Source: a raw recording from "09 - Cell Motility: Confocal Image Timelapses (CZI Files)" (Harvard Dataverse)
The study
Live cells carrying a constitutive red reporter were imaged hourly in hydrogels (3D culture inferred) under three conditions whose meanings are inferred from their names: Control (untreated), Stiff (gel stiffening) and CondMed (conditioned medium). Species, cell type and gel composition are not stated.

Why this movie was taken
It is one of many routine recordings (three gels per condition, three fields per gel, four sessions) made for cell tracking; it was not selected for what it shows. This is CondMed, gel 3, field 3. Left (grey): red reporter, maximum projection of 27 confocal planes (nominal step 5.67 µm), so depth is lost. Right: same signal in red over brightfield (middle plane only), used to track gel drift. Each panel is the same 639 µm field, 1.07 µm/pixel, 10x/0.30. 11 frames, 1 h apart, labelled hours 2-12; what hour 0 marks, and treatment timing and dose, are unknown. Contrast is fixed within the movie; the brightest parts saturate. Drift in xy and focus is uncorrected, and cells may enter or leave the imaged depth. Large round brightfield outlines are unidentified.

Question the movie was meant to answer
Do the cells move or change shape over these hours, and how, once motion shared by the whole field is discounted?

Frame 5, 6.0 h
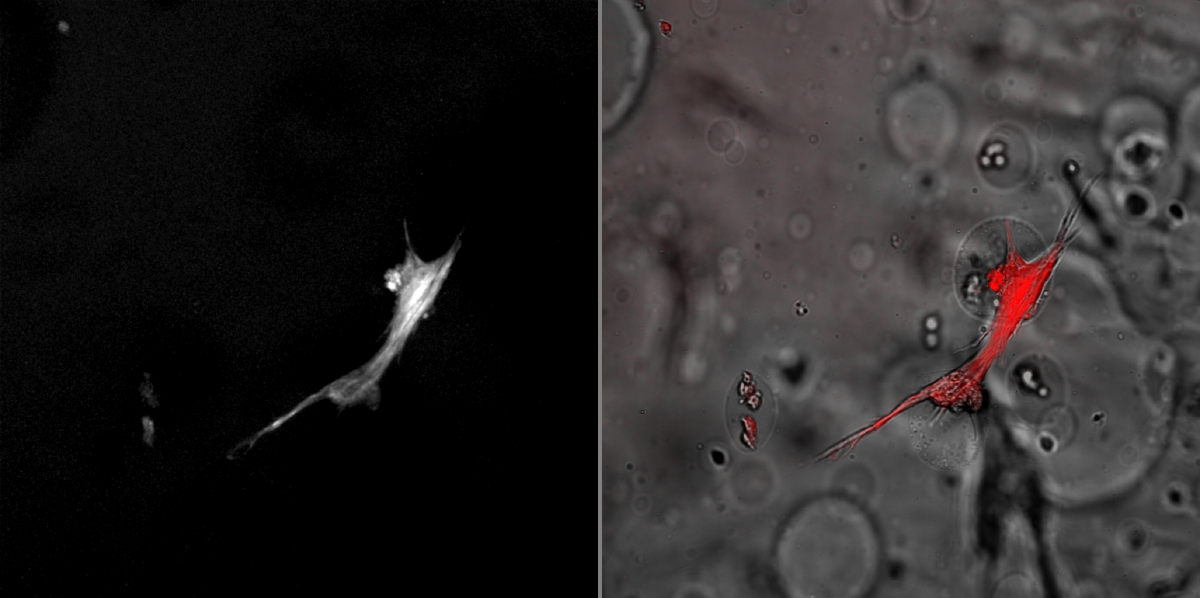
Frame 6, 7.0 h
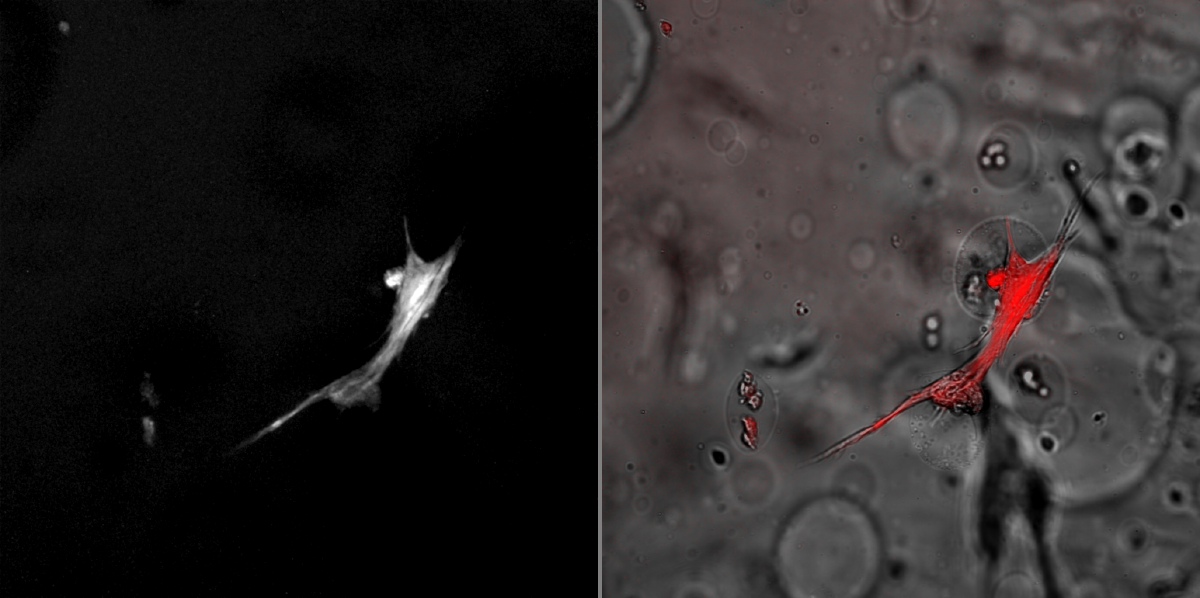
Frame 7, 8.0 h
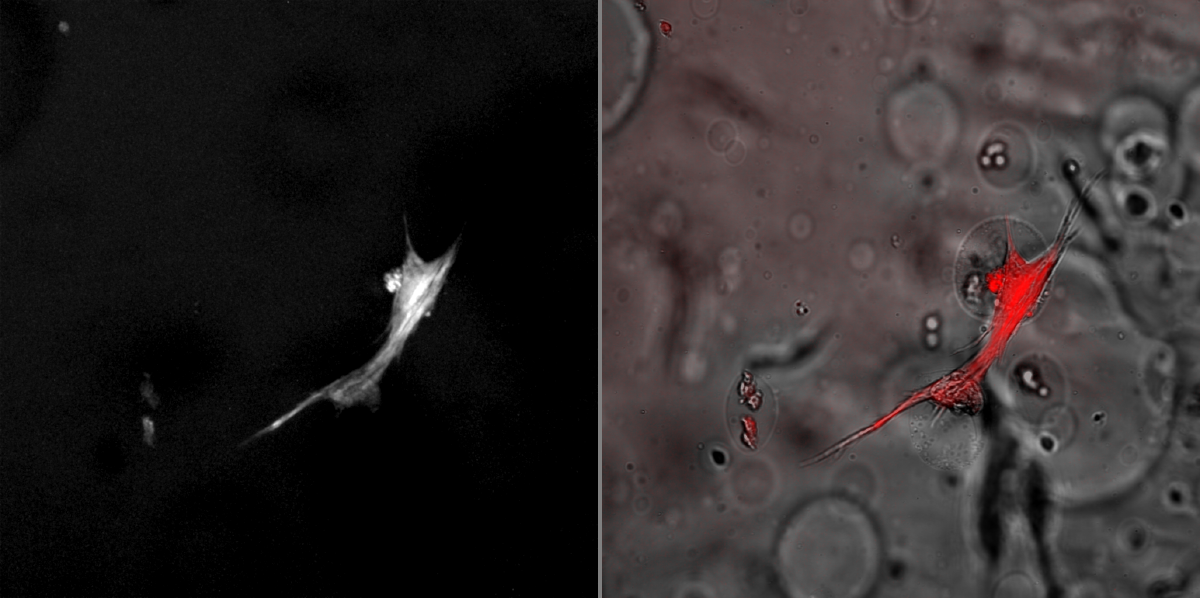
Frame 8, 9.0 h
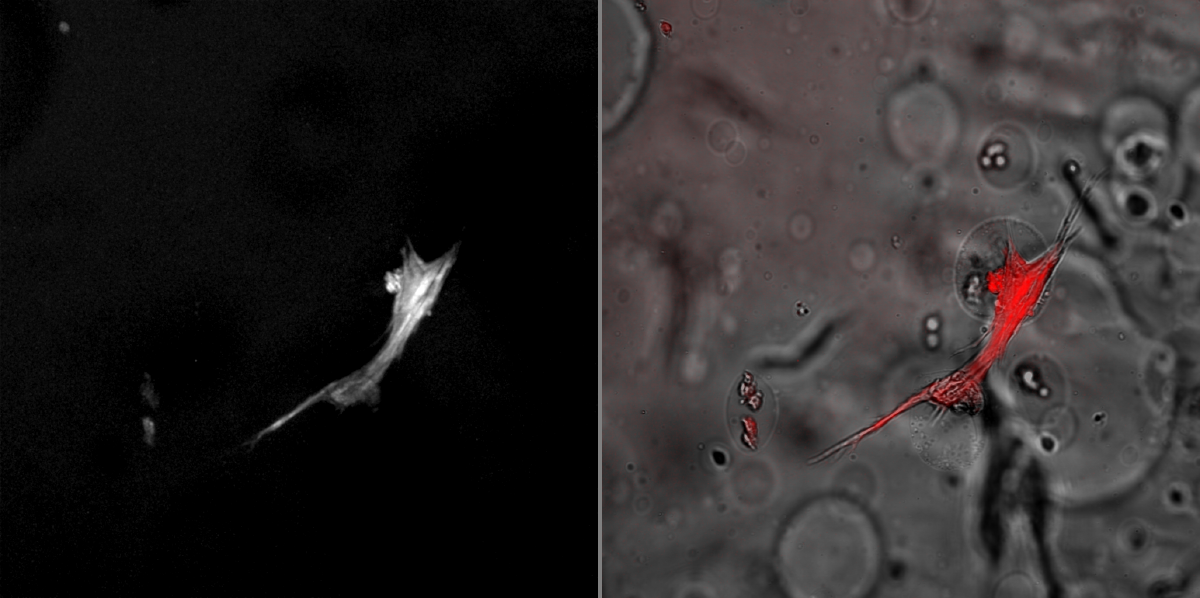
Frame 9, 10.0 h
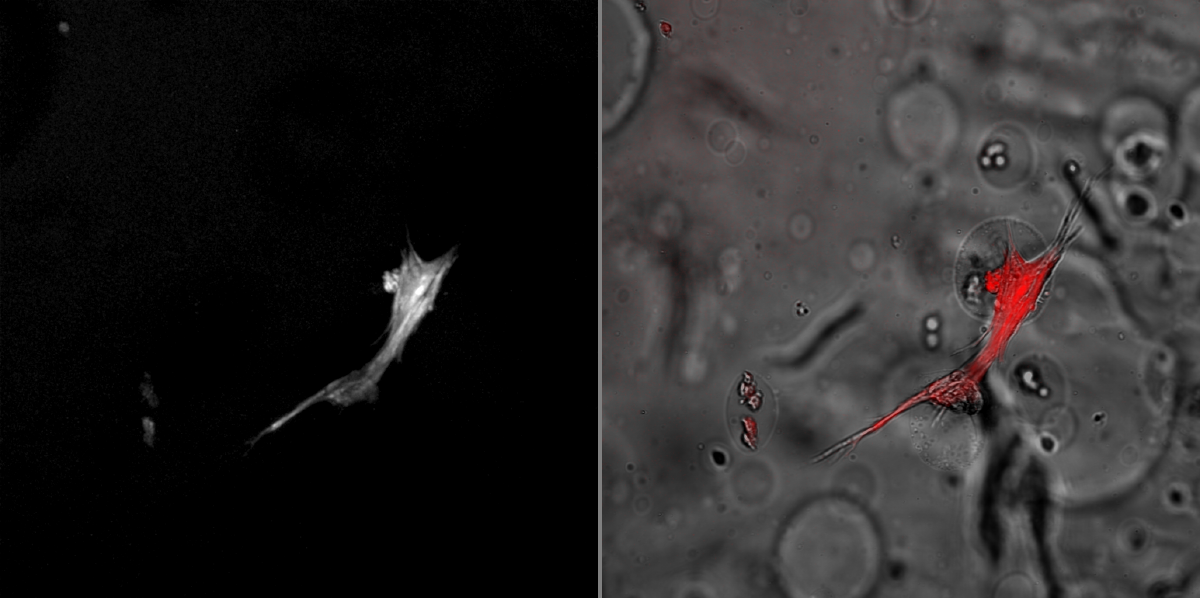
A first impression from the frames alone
The lower swelling loses most of its reporter while its outline stays and both neighbouring regions keep signal. Seen: the swelling dims from 6 h to about a third of its 2 h signal by 12 h, ending as thin strands with a dark gap. Its brightfield outline stays and the upper body loses only about a tenth. Reporter also remains in the process beyond the swelling. Known: a soluble fluorescent protein in one continuous cytoplasm would normally even out far faster than this. Inference: the swelling may be thinning, filling with reporter-excluding vacuoles, or may belong to a separate cell that is losing reporter. Retained signal on both sides argues against simple one-way drainage toward the upper body. A local depth shift out of the stack remains possible.

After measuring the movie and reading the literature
One bulge of a cell fades unevenly
In one gel-embedded cell, a grainy bulge lost roughly 40-70% of its displayed red signal over ten hours while the neighbouring parts mostly lost less; thinning, rearrangement or a slight shift in depth could explain it, and the movie cannot say which.

The decisive tests, a per-region z-stack integral with an end-plane check, and dyes or photoconversion, cannot be run on this projection. The fading is seen; its cause is untested. The claim covers one swelling in one cell.

The cell has a broad upper body, a neck, a granular swelling and a long process. After linearising the display and removing drift, swelling signal stays near its 2 h value until 5 h, then falls to .78 at 6 h and .31 at 12 h. Upper body ends at .85, process .73, neck .60. All 15 overlapping swelling tiles end at .30-.46; outside, the median is .81, though 4 of 65 tiles also fall below .47. An unknown black level could raise the swelling's end value to about .57, still below its neighbours. The last frame is dim everywhere, which exaggerates the final drop.

The first reader argued that soluble protein should even out faster. That is weak: a low-aperture projection reports labelled amount through depth as well as concentration, and the reporter's location in the cell is not stated (inference). Projection could therefore have produced the effect without any reporter being lost.

I favour thinning or rearrangement of the labelled cell over the granular mass, at about even odds. Red retreats to strands and granules rearrange hourly. At matched brightfield sharpness the swelling is dimmer than the rest of the cell, .33-.40 against .78-.81. In Control G1I3 red leaves a process whose outline remains, so an outline outlasting red is not peculiar to conditioned medium.

A local depth shift is the main rival. In CondMed G1I1 total red falls to .02 while outlines remain visible as focus drifts; G1I2 shows a similar loss at one cell end. Field focus in the main movie is stable (.95), but neck and lobe blur, and only 2 of 15 swelling tiles kept sharpness of .95 or more. In those two drifting movies 7 tiles lost red with sharpness above .75, so the sharpness test cannot exclude this rival.

Vacuoles, a second cell or a dying compartment are untested. Drainage to the upper body is not excluded.

None of five other movies repeats the exact pattern; three show a surviving outline after red loss, and a granular end in Control G2I2 keeps its red. The record does not report this. The nearest paper opened, PMC5943362, concerns focus drift only. What is left is one real but probably ordinary instance.

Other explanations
1. Local depth shift out of a shallow effective imaged depth: about 35%. For: in CondMed G1I1 total red falls to .02 while outlines stay visible, and tiles with sharpness below .5 have median red 0-.17. Red lies mostly on brightfield-sharp structures in 5 of 6 movies (not clearly in Control G1I3). Neck and lobe blur here (7.2 to 5.0, 10.4 to 7.4), and swelling tiles are a little less sharp than outside (.78 versus .88). In CondMed G1I1 and G1I2, 7 tiles lost red while brightfield sharpness stayed >=.75 (2 and 5), so sharp brightfield does not prove that a region is still imaged; cell movement through fixed tiles may also cause this. Against: stable field focus (.95) and the sharpness-matched comparison.
2. Reporter-excluding vacuoles, a second cell, or a dying compartment losing reporter: about 10%. For: granular persistent mass. Against: red is continuous with neck and process in every frame. Untested.
3. Shadowing by an object above or below: about 4%. A dark band grows beside the swelling, but brightfield mean inside is steady (58.1 to 55.8).
4. Bleaching, black level or saturation alone: about 1%; the similarly bright process keeps .73.
Drainage into the upper body is not excluded: signal rose there, but from 3-5 h, before the swelling dimmed.

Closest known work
PMC5943362 (opened, passages only) is the nearest paper opened: focus is hard to hold in long time-lapse because of thermal drift and cell motion in 3D; it corrected 40 µm of drift. Same: general focus problem. Differs: whole-field brightfield yeast imaging, no regional fluorescence loss.
PMC6158345 (not opened, opening only): review of actin-based protrusion in 3D matrix. Same: cell shape change in 3D. Differs: no regional reporter measurement seen in its abstract.
Left as new: only this single instance of uneven fading, with its cause unknown. No paper on selective reporter loss from a mid-cell swelling was found, but the search covers titles and abstracts only.

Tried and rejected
Uniform bleaching or display scaling as the whole cause: rejected by the similarly bright process and offset tests.
Whole-field focus drift: small here.
Brightfield sharpness as a depth proxy: detects the obvious loss in CondMed G1I1 and G1I2 (rank correlations .69, .63), weak in the main movie (.27), wide scatter (sharpness .70-.85 keeps median red .74-1.09, IQR .20-1.36 in G1I1). It does not settle depth versus thinning.
Apparent brightfield brightening of the swelling: an overlay effect, mostly gone after unblending. The unblending itself is imperfect, since recovered brightfield still rises with red from 62 to 126.
Fixed-tile fractions in other movies mix movement with fading and were not used as repeat counts.

